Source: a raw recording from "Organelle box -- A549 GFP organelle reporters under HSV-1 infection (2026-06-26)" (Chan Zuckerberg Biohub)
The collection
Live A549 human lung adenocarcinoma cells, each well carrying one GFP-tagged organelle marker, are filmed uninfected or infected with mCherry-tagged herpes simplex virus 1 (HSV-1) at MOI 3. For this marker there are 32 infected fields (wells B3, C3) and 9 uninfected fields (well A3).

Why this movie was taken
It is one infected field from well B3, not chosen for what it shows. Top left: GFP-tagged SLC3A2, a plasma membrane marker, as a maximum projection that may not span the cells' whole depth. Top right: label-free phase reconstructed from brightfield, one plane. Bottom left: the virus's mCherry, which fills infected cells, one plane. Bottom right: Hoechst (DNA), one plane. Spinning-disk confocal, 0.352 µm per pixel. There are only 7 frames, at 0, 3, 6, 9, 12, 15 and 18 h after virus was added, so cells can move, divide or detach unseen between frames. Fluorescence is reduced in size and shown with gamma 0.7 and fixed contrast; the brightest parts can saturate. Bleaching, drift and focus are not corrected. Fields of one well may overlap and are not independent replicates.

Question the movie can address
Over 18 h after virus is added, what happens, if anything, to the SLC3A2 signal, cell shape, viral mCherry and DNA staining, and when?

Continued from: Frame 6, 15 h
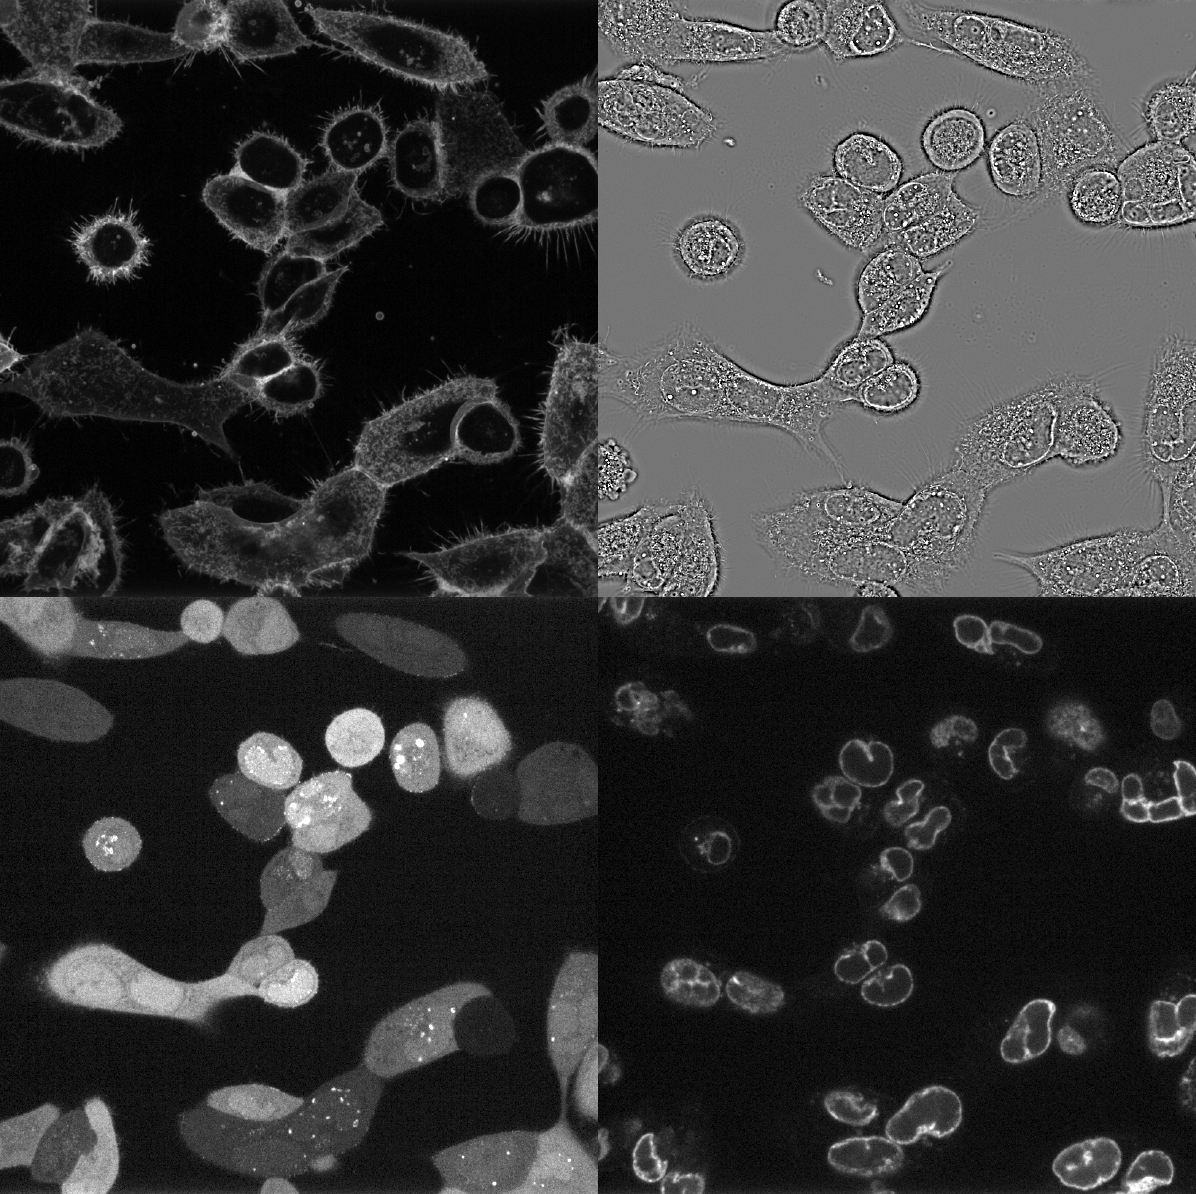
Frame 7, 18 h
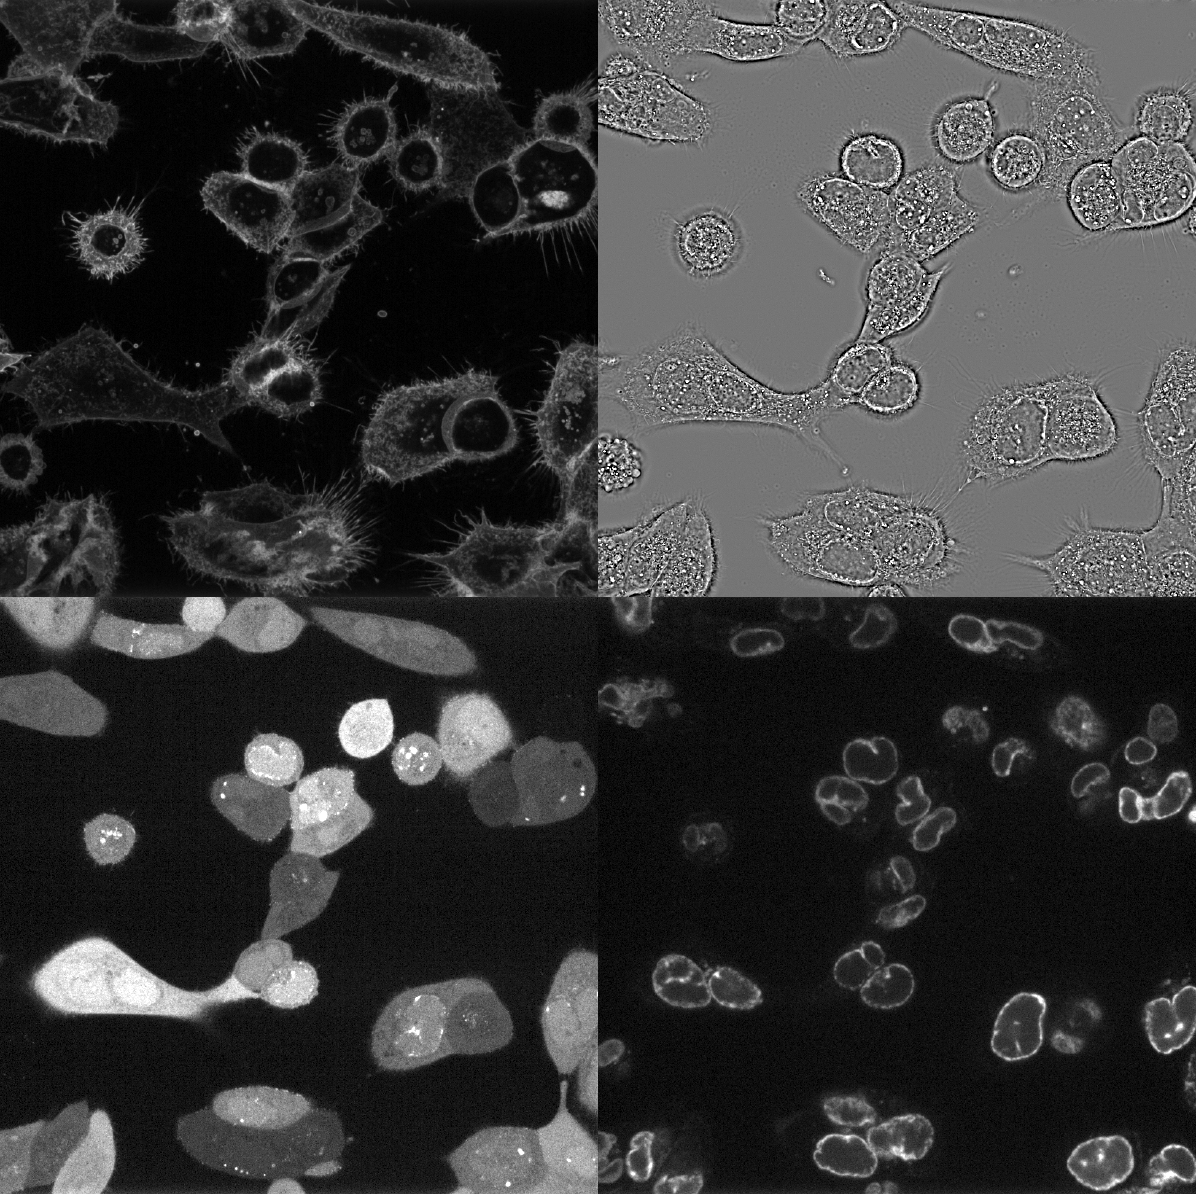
Viral expression is still advancing in the late cells, while many early expressers have nearly plateaued. The long body has brightened again, and its paired nuclei have gone from textured to more rim-stained, fitting later replication-compartment growth. The nearly negative round cell in the lower pair is now clearly positive, and its neighbour holds more mCherry over its nucleus, with puncta clustered there.

The lower group has pulled away from that pair, leaving radial SLC3A2-coated fibres where they had joined. Its two-nucleus mCherry domain persists without a visible border; because two outlined cells stood there at 9 h, late fusion fits better than a cell that was binucleate from the start. SLC3A2 now forms broad patches over this contracting group, probably folded surface membrane, and the bright body within a round cell at the right has grown, perhaps internalised or secretory membrane.

Shape remains uncoupled from reporter level. SLC3A2 still outlines most cells but more faintly: around the bristly cell, whose size has hardly changed since 6 h, it has fallen to about half, so rounding alone does not explain the dimming. Widespread lysis or detachment is not evident.

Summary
A549 cells stay spread by integrin adhesions and actin, and SLC3A2 coats their surface, contacts and fibres. HSV-1 enters, expresses genes from the nucleus and, in other work, builds replication compartments there. At 0 h the cells were mostly flat, with filled nuclei and no detectable mCherry. By 3 h several had contracted. At 6 h about a dozen held weak mCherry, many of them with crescent or rim-stained chromatin, and retraction was widespread. Expression strengthened and spread at 9 h and reached all but a few cells by 12 h. Staggered onset probably reflects differences in infection timing or viral dose.

From 9 to 18 h some cells re-spread while others stayed round or contracted, so infection did not impose one terminal shape. Two cells apparently fused by 9 h, and probably another pair by 15 h. Hollow, rim-stained nuclei predominated by 15 h, consistent with growing replication compartments. SLC3A2 persisted at the surface but dimmed, with internal or folded patches in some cells. Widespread lysis was not seen.

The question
Contraction begins between 0 and 3 h, before detectable mCherry; the reporter appears between 3 and 6 h and is nearly universal by 12 h. Hoechst changes from mostly filled to rim-stained, clearly from 6 h and predominantly by 15 h. SLC3A2-covered area falls from 79% to 47% by 6 h and 38% by 18 h. SLC3A2 signal per covered area falls by about 45% over 18 h. Two other infected fields shrink and dim similarly, whereas three uninfected fields fill to 90–96% cover, keep their SLC3A2 signal, continue dividing and keep filled nuclei (compare 0, 6, 9 and 18 h). These changes therefore belong to the infected wells, and bleaching alone does not explain the dimming. How much is true protein loss is unresolved, because cell height and captured depth also affect brightness. The uninfected fields come from one well, and 3 h gaps hide the order of events within single cells.

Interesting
1. Contraction precedes detectable reporter, yet one rounded cell re-spreads by 9 h and others later spread while expressing strongly. Early entry or immediate-early activity may trigger contraction that some cells reverse. The timing is clear and the link to the infected wells strong, the trigger uncertain; compare UV-inactivated-virus wells every 10 minutes, with an actomyosin inhibitor.

2. SLC3A2 dims at the surface while internal patches become conspicuous, including a bright body that grows in a round cell from 15 to 18 h. Reduced synthesis, endocytosis, blocked secretion or deep surface folds could explain them. I am fairly sure the signal falls, but not that it is internalised. Surface-only antibody labelling, z-stacks and Rab or Golgi markers would distinguish these.

3. Two cells that were apart at 3 h and touching at 6 h share one borderless, evenly labelled body from 9 h; a lower pair, separate at 9 h, matches in mCherry by 15 h. Fusion is likely for the first and plausible for the second, although it is rare in ordinary HSV-1 infection (PMC5962101). Similar mCherry alone is not enough: two chain cells reach similar levels while keeping an SLC3A2 border. Mix differently labelled cells, image in 3D and block viral fusion.

